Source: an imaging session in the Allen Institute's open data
# Full-screen gratings, especially fast ones, quieten the top of a mouse's visual cortex

Drifting stripes are the classic way to make visual cortex fire. In this mouse they mostly did the opposite. Averaged over a wide range of high-contrast gratings, excitatory neurons in layer 2/3 of the primary visual cortex were less active than in front of a blank grey screen. Gratings suppressed twice as many cells as they excited, and near the top of the layer seven times as many. Speed mattered: at the slowest drift, excitation and suppression balanced across the layer, although the upper cells were still quietened.

The cells were not blind. Some of the suppressed ones responded strongly when the grating was shrunk to a small patch, and a third of all cells had a favourite full-screen grating, usually a slow one. The circuit behaved as if almost any large pattern applies a brake, which each cell overcomes for only a few patterns, or for none.

## The circuit and the experiment

Layer 2/3 pyramidal cells receive visual input from layer 4 and pass their output to other cortical areas. Other work has shown how inhibitory neurons restrain them. Somatostatin-expressing interneurons pool excitation from a wide stretch of layer 2/3, respond more as a stimulus grows, and inhibit the pyramidal cells (Adesnik and colleagues, 2012, reviewed by Barker and Baier, 2013). This contributes to surround suppression, in which a large stimulus evokes less firing than a small one. A second class, the VIP interneurons, inhibits the somatostatin cells and is itself suppressed by high-contrast gratings (Millman and colleagues, 2020). A large, strong grating should therefore both apply inhibition and remove a source of relief from it.

The mouse was a 105-day-old female whose Cux2-expressing excitatory neurons carried the calcium indicator GCaMP6f. A two-photon microscope followed four sites in primary visual cortex for 68 minutes, at 9.5 frames per second. Each site was imaged at an upper depth of 130–140 µm and a deeper one of 250–270 µm. Labelling was sparse, with bright cell bodies standing alone and only 9 to 32 active cells in each 400 µm field. In all, 164 distinct cells gave clear signals, 47 upper and 117 deeper.

The mouse had no task and sat still 88% of the time. It first saw ten minutes of small grating patches, flashed four a second across 81 positions. After a ten-second pause came 1,500 full-screen gratings at 80% contrast, each lasting one second and followed by 1.25 seconds of grey. There were 100 kinds, combining four orientations, five stripe widths and five drift rates. Each orientation drifted in one direction only, so cells preferring the opposite directions never saw their best stimulus. A final minute passed without stimuli.

Below, "activity" means firing inferred from rises in calcium. "Large transients" are the clearest of those rises, probably bursts of spikes. All measurements come from this one session.

## Suppression is the commonest response

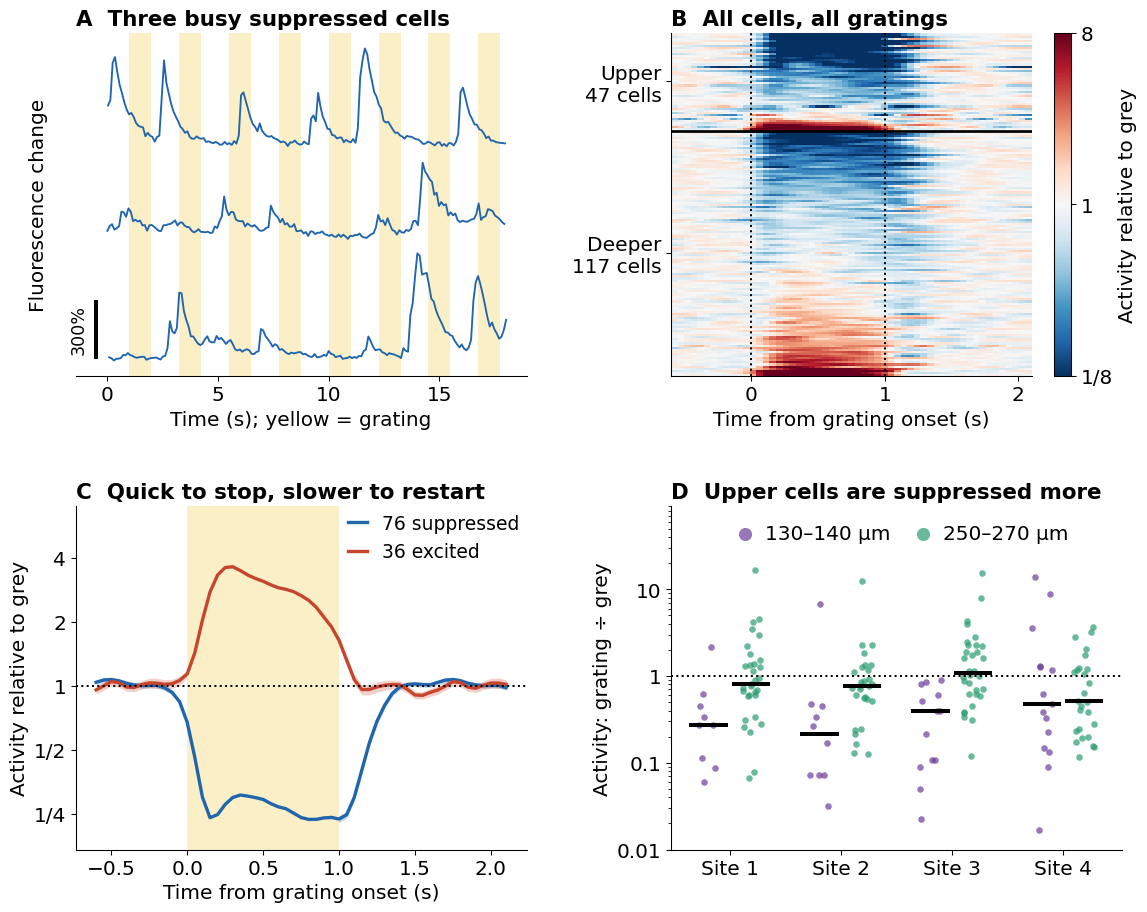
Averaged over all gratings, 76 of the 164 cells (46%) were reliably suppressed, 36 (22%) were excited and 52 showed no net change (first figure, A–C). The median suppressed cell fell to 26% of its activity on grey, and the median excited cell rose 2.5-fold. The suppressed group produced 4.5 large transients per cell per minute on grey and 0.8 during gratings. The summed activity of the whole sample dropped by 42%, although a few very busy cells contributed much of that drop.

The balance depended on drift rate. At one cycle per second, about 22% of cells were suppressed and as many were excited, and summed activity equalled its grey level. The two finest stripe widths at that rate even raised it by about 40%. At eight cycles per second, 41% of cells were suppressed and only 7% excited, and summed activity fell by nearly two-thirds.

Suppression set in quickly. It was essentially complete within about 0.1 seconds, while the excited cells were still climbing to their peak at 0.3 seconds, and it held for the whole stimulus. Imaging blurs these times by about a tenth of a second, so it cannot say whether inhibition truly arrives first.

Suppression was also a stable property of each cell. Of 59 cells that were clearly suppressed in the first half of the gratings, 58 were still below their grey level in the second half. It did not come from correcting for the glow of surrounding tissue, because 66 of the 76 cells also lost large transients in their uncorrected fluorescence. On trials without wheel or eye movement, the median suppressed cell still fell to 25%.

This is more suppression than earlier work would suggest. Millman and colleagues found that Cux2 cells as a population preferred low contrast to high, but that outright suppression was rare outside VIP cells. They used only one cycle per second, the rate that suppressed least here. The 1,500 trials also expose decreases in cells that seldom fire. Rapid local inhibition is a likely cause, although a withdrawal of excitatory input would look the same in calcium.

## The upper cells are hit hardest

A step of about 120 µm in depth changed the balance (first figure, B and D). Among upper cells, 35 of 47 (74%) were suppressed and five were excited. Among deeper cells, 41 of 117 (35%) were suppressed and 31 were excited. During gratings the median upper cell kept 33% of its grey activity, and the median deeper cell kept 82%. At the slowest drift the two depths moved in opposite directions, to about 40% and 130% of grey.

Much of the difference lay in what the cells did on grey. There the median upper cell produced 1.7 large transients per minute and the median deeper cell about 1.0. During gratings the two were statistically indistinguishable, at 0.7 and 0.9. The upper cells had more ongoing activity to lose.

The depth difference appeared at three of the four sites. At the fourth, cells at both depths fell to about half. Cell brightness did not explain the difference, but selection could enlarge it. The upper planes held many cell-sized spots without clear activity, most barely brighter than their surroundings. If every such spot counts as a cell, the median upper cell kept 71% of its grey activity and the median deeper cell 84%.

Other studies have found that visual responses strengthen with depth in this layer (O'Herron and colleagues, 2020). Deeper cells receive more input from layer 4, whereas upper cells draw a larger share from within layer 2/3 (Weiler and colleagues, 2022). That wiring offers a plausible explanation. Deeper cells may have feedforward drive to set against inhibition, while upper cells depend on neighbours that are themselves being quietened. This session suggests that some cells near the surface that seem unresponsive are in fact strongly suppressed.

## Excitation is narrow and suppression is broad

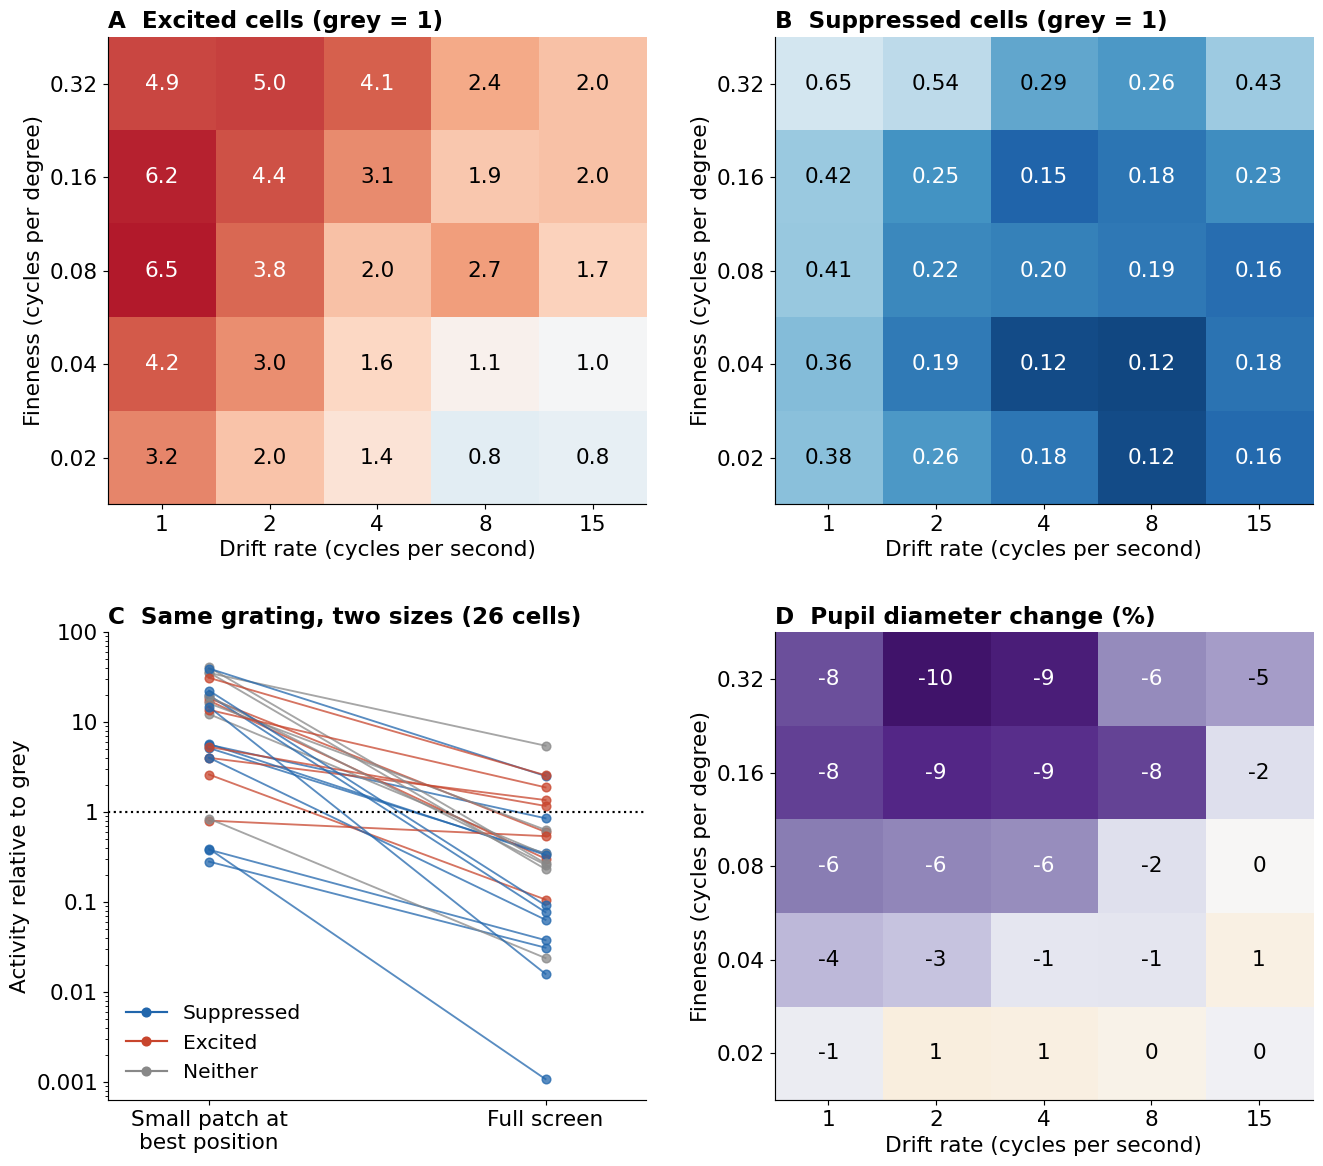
Fifty-seven cells (35%) were reliably driven above their grey level by a favourite grating, judged on trials not used to choose it. They were very particular. Judged the same way, the third-ranked of the 100 gratings gave the median such cell about 20% of its best response, and the tenth-ranked gave 8%. Turning the favourite by 90 degrees left 5% or less.

These cells strongly favoured slow drift. Forty-three of the 57 preferred one cycle per second, the slowest rate offered, so their true optimum may be slower still. The excited group reached about six times its grey activity for slow stripes of 0.08–0.16 cycles per degree. It gained nothing from coarse, fast ones (second figure, A).

Suppression was far less choosy (second figure, B). All 100 gratings lowered the average activity of the suppressed group, and the four orientations did so about equally, to between 25% and 28% of grey. Coarse stripes drifting at four to eight cycles per second were most effective and left only 12%. The finest, slowest stripes left 65%.

The two responses could coexist in one neuron. Twelve of the 76 suppressed cells had a favourite grating that drove them, by a median of sevenfold. "Suppressed" and "excited" therefore probably describe positions along a continuum. The simplest account is that each cell receives sharply tuned excitation together with inhibition pooled from many differently tuned sources. Fast, coarse gratings evidently reach this circuit, even though few of the recorded cells fire to them. Whatever supplies the suppression must respond to a wider range of speeds than these cells do.

## A small patch can drive cells that the full screen silences

Twenty-six cells had a clear receptive field, meaning that their activity depended strongly on where a small patch appeared. Some of the full-screen gratings had the same stripe width, drift rate and contrast as the patches, which allows a comparison of size (second figure, C). All 26 cells were more active with a patch at their best position than with the full screen. The median full-screen response was just 4% of the patch response.

Eleven of these cells belonged to the suppressed group. A well-placed patch lifted eight of them above their grey level. Across all eleven, the median was 5.6 times the grey level for the patch and 0.08 times for the full screen. For seven of the eight, the size of the pattern reversed the sign of the response. This is what strong surround suppression predicts, although the cells were chosen for their sensitivity to patches and the two sizes came in separate blocks.

Suppression did not always need a large pattern. About a dozen suppressed cells, mostly upper ones, had a zone of the screen where a single patch cut their activity to roughly a tenth of its grey level, judged on trials not used to find the zone. Most suppressed cells had no clear excitatory field, so surround suppression is untested for them.

Somatostatin interneurons are one suspect, but no interneurons were recorded. Those cells draw on layer 2/3 firing, yet suppression was deepest for the gratings that drove the recorded cells least. Inhibition driven from layer 4, or a loss of input, would fit at least as well.

## The pupil has its own stripe preference

Gratings also constricted the pupil, by 4% of its diameter on average, beginning about 0.3 seconds after onset. The effect depended steeply on the pattern (second figure, D). The two finest stripe widths gave about 7%, and up to 10% at slow drift, while the coarsest gave none.

Constriction cannot be what silences the cells. It starts after they have fallen quiet, and the coarse gratings that leave the pupil unchanged are among the strongest suppressors. The pupil's preferences instead resembled those of the excited cells, with a rank correlation of 0.76 across the 25 combinations of width and rate. Across repeats of the same combination, however, the two were almost unrelated. A shared retinal signal is a reasonable guess. Screen brightness was not measured, so small brightness differences between gratings remain possible.

## What happens when the gratings stop

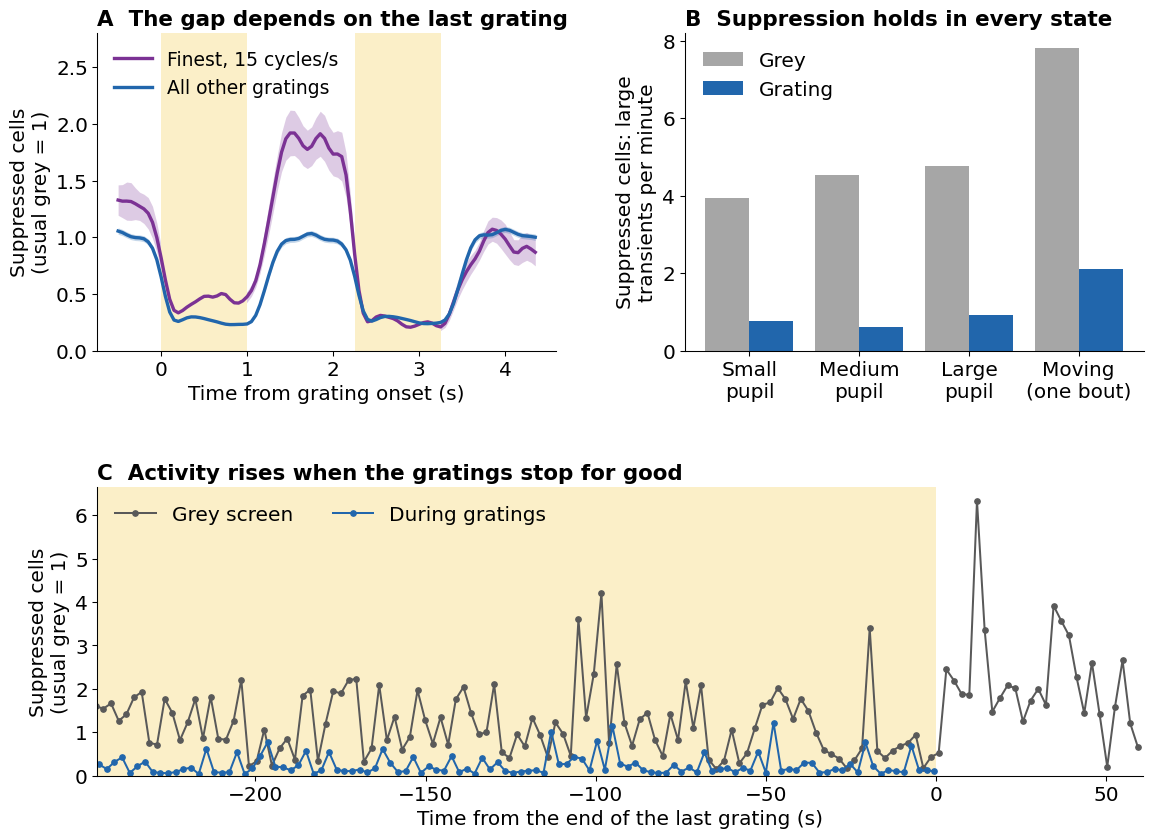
Activity on grey could have been a rebound from the preceding grating, but most of it did not behave like one. Suppressed cells recovered halfway about 0.25 seconds after a grating ended and almost fully by 0.4 seconds. They then held a plateau. Fewer than a dozen of the 164 cells gave a burst at stimulus offset. During the ten-second pause after the patches, before any full-screen grating had appeared, the suppressed cells already produced 5.0 large transients per minute.

The height of the plateau did depend on what had just been shown (third figure, A). After coarse, slow gratings it was 0.8 times its usual level. After the finest stripes at the fastest rate it was 1.8 times its usual level, and it stayed high until the next grating cut it off. By the following gap the excess had gone. This oddity appeared in both halves of the session and survived allowance for pupil size, movement and prior activity.

The start and end of the grating series hint at an explanation. Over the first 100 gaps, the suppressed cells managed only 2.8 large transients per minute, down from 5.0 in the pause. When the series ended, their rate rose within a few seconds. It averaged 7.1 over the final minute, against 4.6 in the gaps just before (third figure, C). The pupil widened for part of that minute, but activity was also raised while it was small.

One guess is that gratings leave behind a weaker suppression lasting a few seconds, so that the short gaps never show the cells' full resting activity. The finest, fastest grating may leave little of this residue. A true rebound specific to that grating would fit as well. Each block change happened only once, and just 47 of the 76 cells shared in the final rise. Gap activity also crept upward through the hour, from 3.7 to 5.2 transients per minute between the first and last thirds. That could reflect habituation, changing arousal or the 4–14 µm by which the focus drifted.

## Arousal raises activity without lifting the brake

Pupil size before each grating gives an index of arousal. From the third of trials with the smallest pupil to the third with the largest, the excited cells' rate during gratings rose from 2.8 to 4.4 large transients per minute. The suppressed cells' rate on grey rose from 3.9 to 4.8, partly along with small movements and time in the session. Yet gratings removed about 80% of the suppressed cells' transients in both states (third figure, B). Over this range, arousal seems to scale activity up, perhaps through neuromodulatory input, while the stimulus sets the proportion that gets through.

The mouse moved in earnest only once, for about 100 seconds, with its pupil about 1.8 times the usual diameter. The suppressed cells reached 7.8 transients per minute on grey, and gratings still removed 73% of them. Five cells supplied four-fifths of that rise, however, and among the rest gratings removed only about half. The suppression is therefore not peculiar to a resting animal, although movement may weaken it.

Across the grating series, arousal was widely shared among the cells: 20 random cells predicted pupil size on held-out trials with a correlation of 0.55, and all 164 reached 0.76.

## Silence reports presence, and firing reports identity

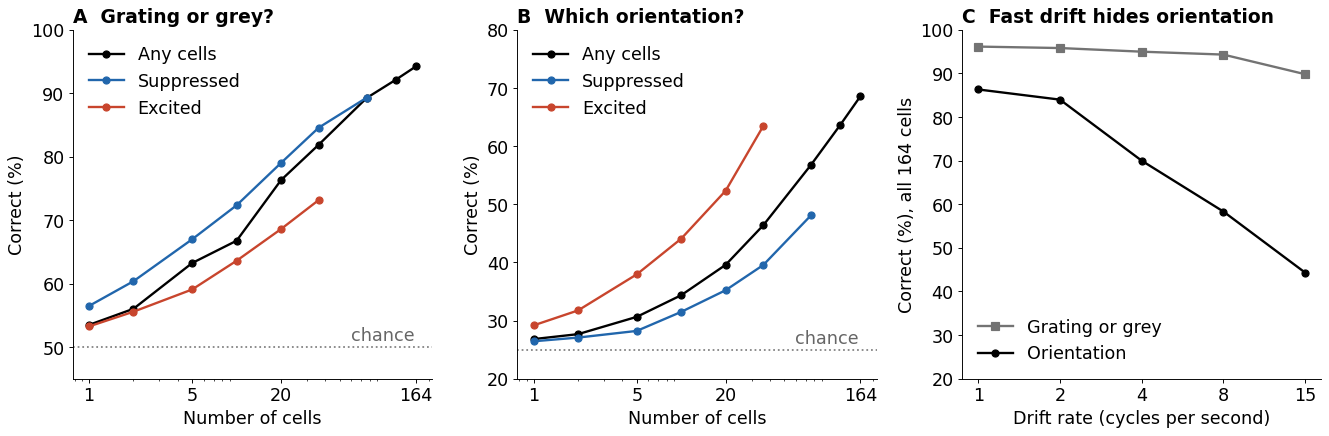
A linear readout of single trials shows what a downstream neuron could learn from these cells (fourth figure). All 164 together distinguished grating from grey on 94% of held-out trials. Twenty suppressed cells reached 79%, beating twenty excited cells at 69%. Depth mattered in the same way, with twenty upper cells reaching 83% and twenty deeper cells 69%. An excited cell is a poor detector because it ignores most gratings, whereas a busy cell that stops for nearly all of them is a useful one. At the slowest drift, which the excited cells favoured, they detected gratings at least as well as the suppressed cells.

For orientation the overall ranking reversed. Twenty excited cells identified the correct one of four on 52% of trials, and twenty suppressed cells on 35%, where chance is 25%. The 36 excited cells alone reached 64%, close to the 69% of the whole sample. The whole sample identified stripe width on about 70% of trials and drift rate on 49%, against a chance level of 20%. Accuracy was still rising at 164 cells.

Fast drift pulled the two messages apart. Between 1 and 15 cycles per second, orientation accuracy fell from 86% to 44%, while detection fell only from 96% to 90%. At high rates this population signals clearly that a pattern is present but says much less about which one.

Whether the brain uses the silence as a signal is unknown. It may simply clear away background firing, so that the few well-matched cells stand out. Nor is it certain that these sparse, bright cells, identified only by their genetic label, represent their unlabelled neighbours. What this session shows is that, for these cells, a grey screen was an active state, and the commonest effect of a large pattern, unless it drifted slowly, was to interrupt it.

